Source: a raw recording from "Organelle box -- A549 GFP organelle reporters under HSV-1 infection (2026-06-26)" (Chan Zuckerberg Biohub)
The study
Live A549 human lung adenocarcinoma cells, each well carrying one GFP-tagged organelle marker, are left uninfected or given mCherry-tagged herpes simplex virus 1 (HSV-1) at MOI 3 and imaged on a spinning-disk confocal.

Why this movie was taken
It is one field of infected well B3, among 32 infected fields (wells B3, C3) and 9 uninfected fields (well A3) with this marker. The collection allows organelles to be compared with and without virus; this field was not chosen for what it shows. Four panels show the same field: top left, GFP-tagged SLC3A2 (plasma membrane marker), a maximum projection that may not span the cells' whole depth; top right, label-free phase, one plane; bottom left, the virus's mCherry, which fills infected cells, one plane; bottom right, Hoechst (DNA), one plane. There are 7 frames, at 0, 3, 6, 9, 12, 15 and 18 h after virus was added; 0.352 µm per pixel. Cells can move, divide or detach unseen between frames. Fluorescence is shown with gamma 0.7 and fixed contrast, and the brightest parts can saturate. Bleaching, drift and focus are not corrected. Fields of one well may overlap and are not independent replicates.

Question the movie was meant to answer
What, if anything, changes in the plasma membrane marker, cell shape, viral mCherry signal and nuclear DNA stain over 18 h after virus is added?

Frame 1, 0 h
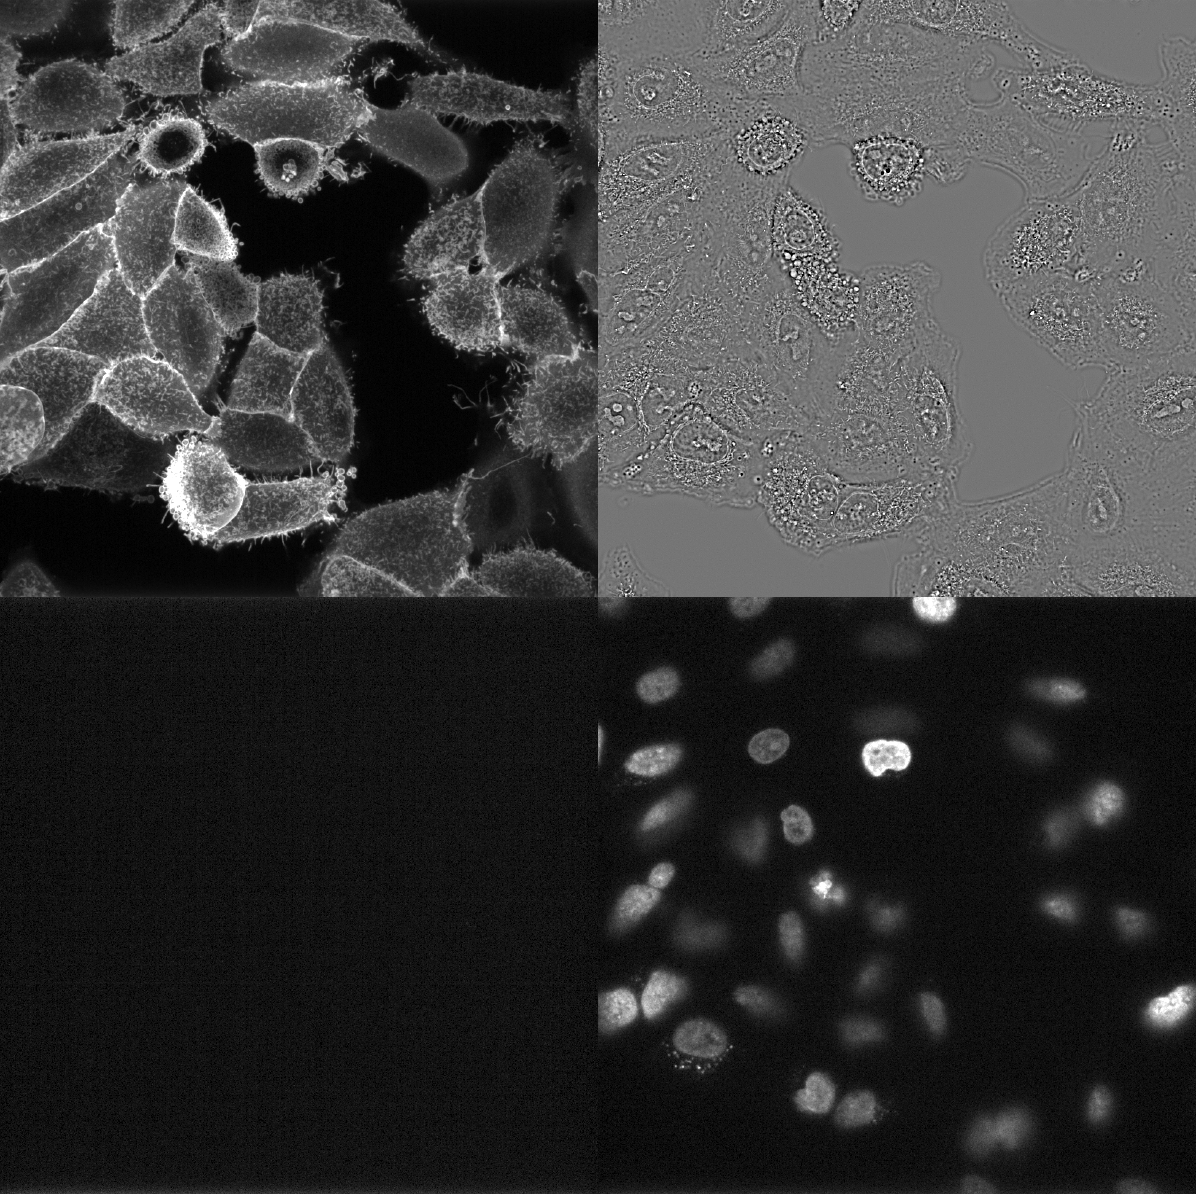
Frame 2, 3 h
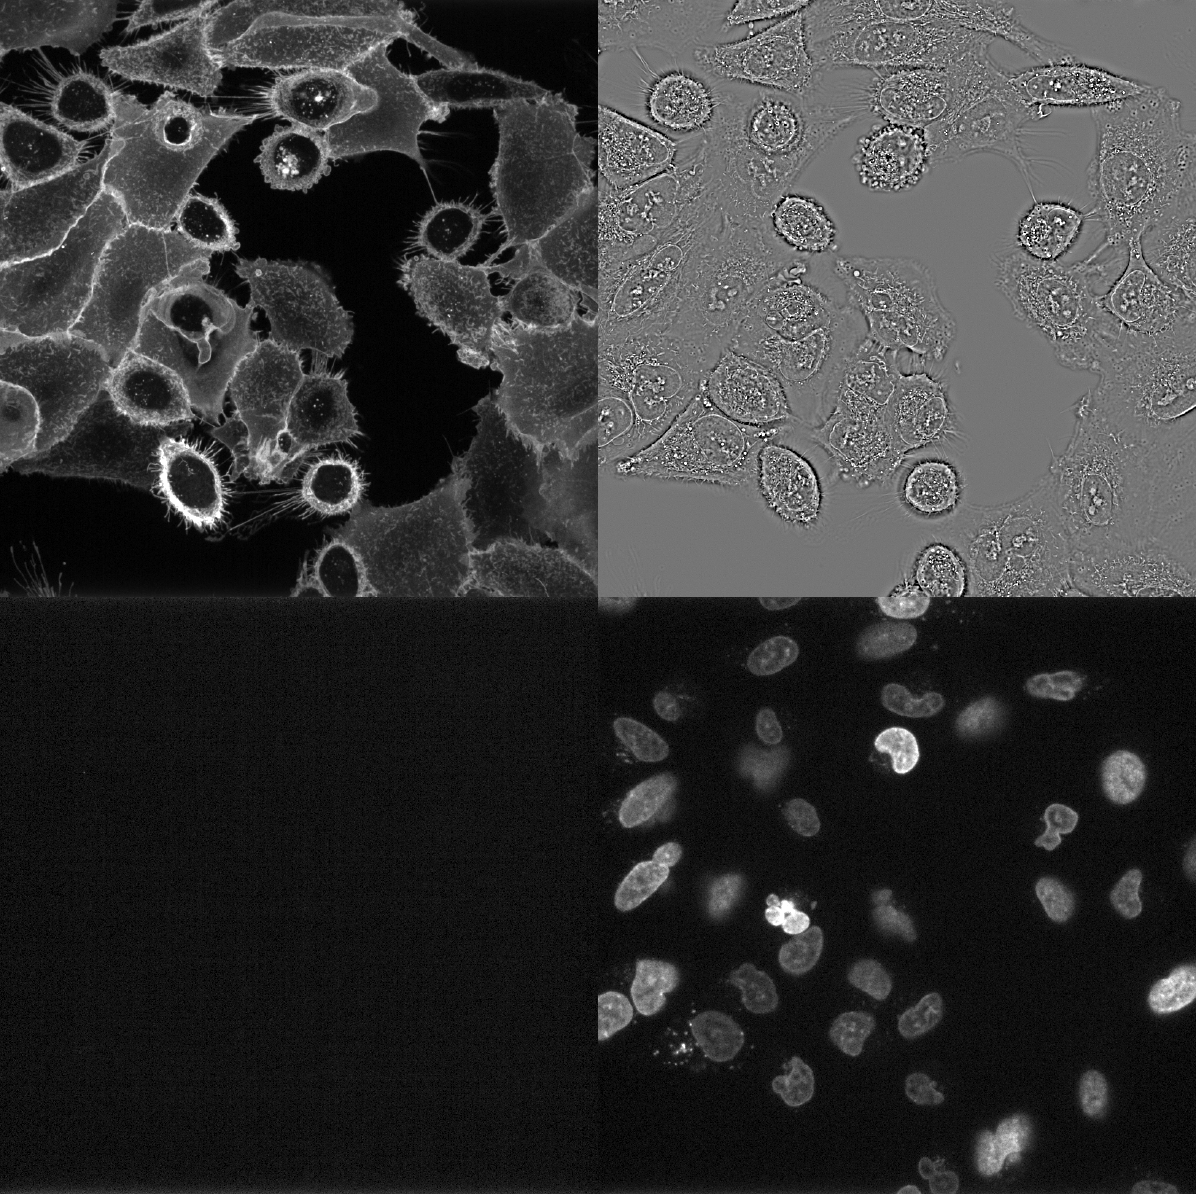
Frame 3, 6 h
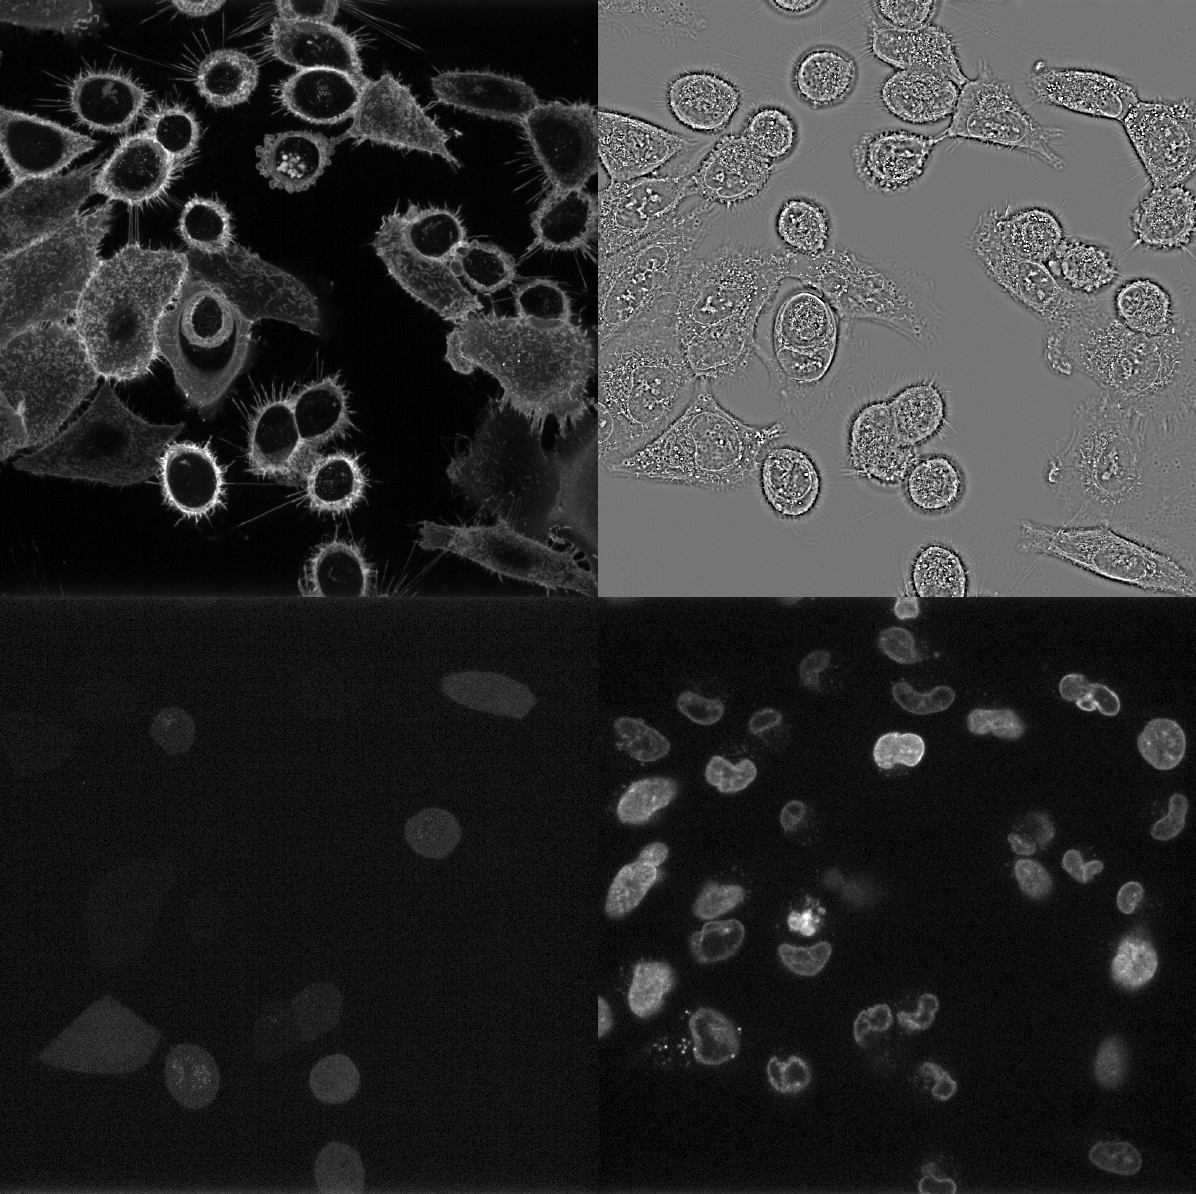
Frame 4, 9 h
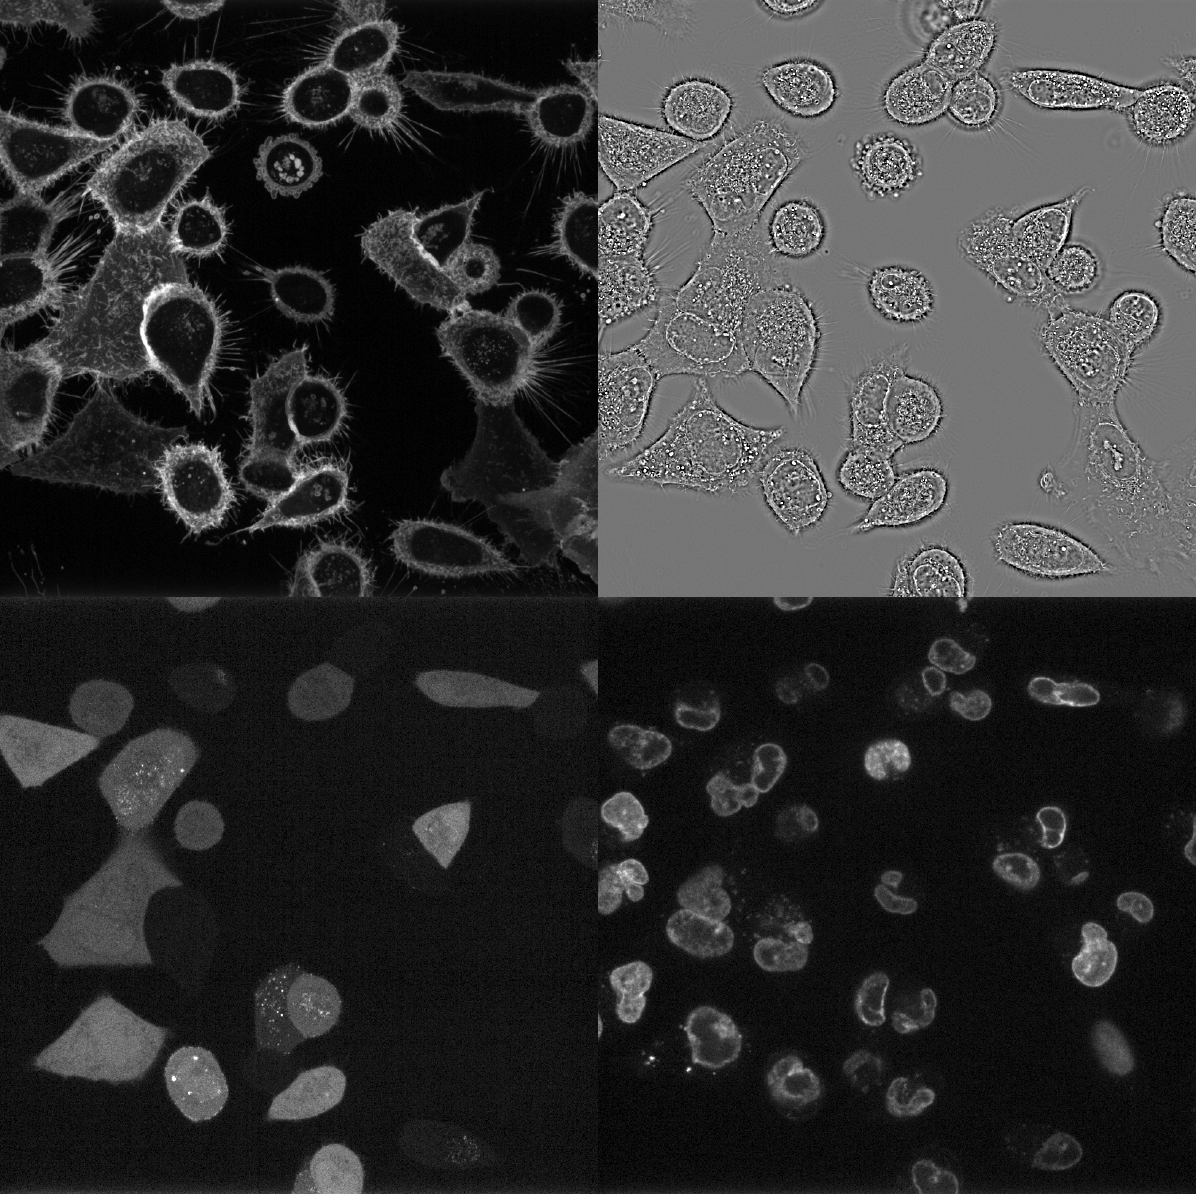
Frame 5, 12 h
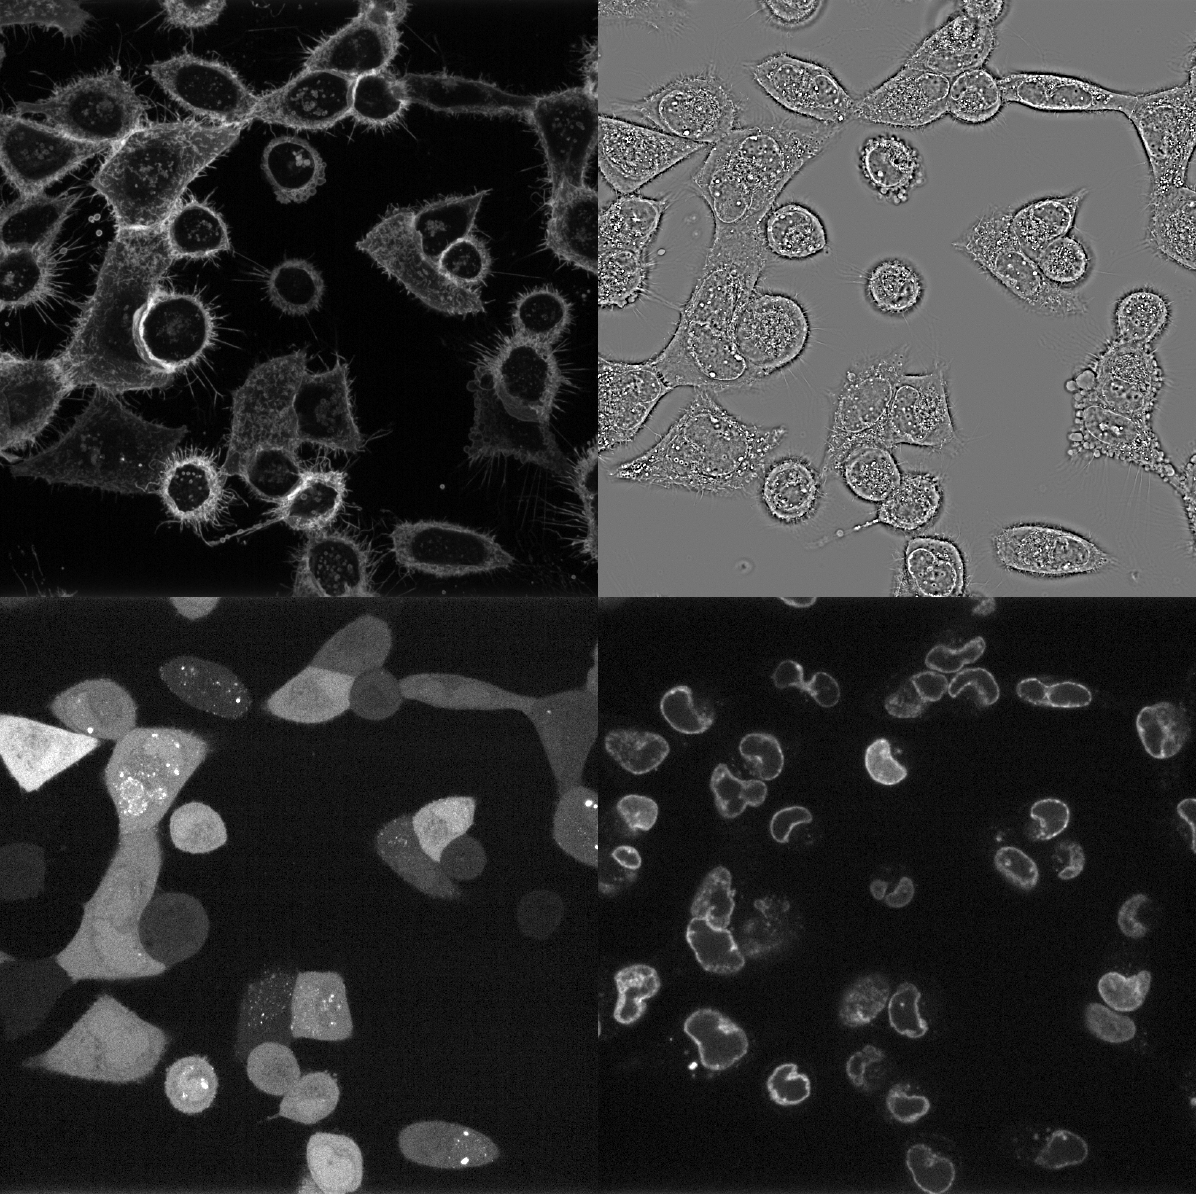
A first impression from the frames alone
Contraction and loss of cell contacts precede detectable reporter. Frames: about eight to ten cells are compact at 3 h with no mCherry anywhere, and most cells on the open sides are round or spindle-shaped at 6 h, when only about nine carry faint reporter. Uninfected fields spread over the same time. Inference: entry, tegument proteins, immediate-early products or a soluble factor in the inoculum could weaken adhesion before the reporter accumulates. The split between rounding and mCherry at 6 h would also allow a bystander response. There is only one uninfected well, so a well or inoculum effect is not excluded.

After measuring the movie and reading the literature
Infected cells contract before the viral reporter shows
In wells given herpes virus, 41 of 157 lung cells were compact by 3 hours and 93 of 159 by 6 hours, most before the virus's red marker could be detected, while almost none were compact in two uninfected fields; what causes this is untested.

HSV-1 is known to make cultured cells let go of their neighbours and round up. The question was whether this starts before the virus's reporter is visible, and whether uninfected bystanders take part.

The cause cannot be tested here. There is no virus-free inoculum, inactivated virus or drug control, only one uninfected well, and frames are 3 h apart. A same-cell test that would have favoured direct infection came out against the strong claim: shape at 3 h correlates with reporter at 6 h, but so does shape at 0 h, before any contraction. The change in shape from 0 to 3 h shows no link, and neither does the GFP footprint at 3 h. I had first read the correlation as a forecast and withdraw that.

What is seen is firm. In four infected fields, compact cells go from 10 of 146 at 0 h to 41 of 157 at 3 h and 93 of 159 at 6 h. In two uninfected fields they are 0 of 52, 0 of 60 and 1 of 66. At 3 h one nucleus region passes the reporter threshold, at a bright image edge. At 6 h, 58 of 93 compact cells still have no detectable reporter, and 10 of 66 cells that are not compact already have it. The order therefore differs between cells. In the main field most of the loss of area falls between 3 and 6 h (869 to 490 µm2 per cell); the change at 3 h is modest.

Two counts need correcting. About 12-14 cells, not nine, carry reporter at 6 h once contrast is stretched. And the reporter at 3 h is at the detection floor: contracted cells are slightly redder than spread ones, by infection or by thickness.

Bystander contraction is disfavoured, not excluded. Of 33 compact reporter-negative cells followed from 6 to 12 h, 28 turned positive, and 157 of 161 nuclei were positive at 18 h. Too few spread cells could be followed for comparison. Rim-weighted DNA stain in compact reporter-negative cells suggests infection, but better focus could give it.

Projection and single-plane imaging can make round cells look hollow or brighter, but not open gaps and retraction fibres in both GFP and phase. The best reading is an ordinary early cytopathic effect with a lagging reporter. The record reports no results. The nearest paper places rounding at the early-to-late transition in fibroblasts, after ICP0 appears at 2-3 h (PMC7948757). What remains new is small: the timing in A549 cells.

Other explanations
A. Soluble factor, inoculum or well/handling effect: about 18%. For: one uninfected well; slight 0 h difference; no same-cell link between contraction and reporter. Against: both infected wells agree, onset is mosaic, and cells stay round for 18 h.
B. Bystander response in cells not yet infected: about 7%. Against: 28/33 compact reporter-negative cells become positive by 12 h and 157/161 nuclei by 18 h. But turning positive later does not show the cell was infected when it contracted, so this is disfavoured, not excluded.
C. Focus, projection, dimming or display: about 3%. The GFP projection may not span cell height, which makes round cells look hollow, and the reporter is one plane; neither creates the gaps and retraction fibres seen in GFP and phase in 4 of 4 fields. Display contrast did lower the reader's reporter count.
D. Mitotic rounding: about 2%. Real in controls (metaphase, anaphase; A_3_5 at 6 h), but infected round cells have interphase indented nuclei and persist.

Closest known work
Nearest, PMC7948757 (opened, passages): HSV-1 eYFP-ICP0/gC-mCherry virus in HFF fibroblasts. ICP0 signal at 2-3 hpi; cells 'start to round up' at stage 3, when gC appears; stage 4 cells are round with thin protrusions and indented nuclei. Same: asynchronous rounding, reporter time set by gene class. Differs: fibroblasts, rounding placed at the early-to-late transition. Left as new: in A549, compact cells at 3 h and many at 6 h without detectable reporter, which a slow reporter would give.
PMC5215335 (opened, passages): pUL7-pUL51 sits at focal adhesions; mutants lacking it round faster than wild type; fixed cells at 8 and 16 h.
PMC6249643 (opened, passages): label-free holo-tomography of HSV-1-GFP in HeLa; HSV-1 index changes late; no contraction-before-reporter result in the passages read.
PMC10385634 (opened, passages): ICP4-Rap1b-CDC42/RAC1 remodelling in corneal cells; candidate mechanism only.
PMC2882321 (opened, only a reference-list hit; abstract): ICP0 dismantles microtubules; candidate mechanism.
PMC5676043 (opened, passages): single-cell HSV-1 reporter variability in H1299; no contraction timing in the passages read.

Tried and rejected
Claim that early contraction forecasts early reporter: first pass gave within-field rho 0.39, p=0.0001, partial 0.28 given 6 h phase, significant alone in 2 of 4 fields (first-pass one-sided permutation, duplicates not merged). Rejected after merging duplicates and using 0 h state and the GFP footprint. A 3 h compact against 6 h positive table gave 12/24 and 8/45, p=0.011, but it does not adjust for 0 h state. Partial 3 h phase given 0 h and 6 h phase is 0.29, p=0.04, one of ten tests, not relied on.
Phase at 6 h against red at 12 h in reporter-negative cells: nothing (rho 0.05, n=53). Fixed-threshold GFP cover alone: little change at 3 h and confounded by dimming. Red hits at 3 h in B_3_13: at the image bottom edge, discarded. Rim/core Hoechst as proof of replication: rejected because focus changes with rounding. Nuclear matching uses proximity over 3 h gaps and loses cells.

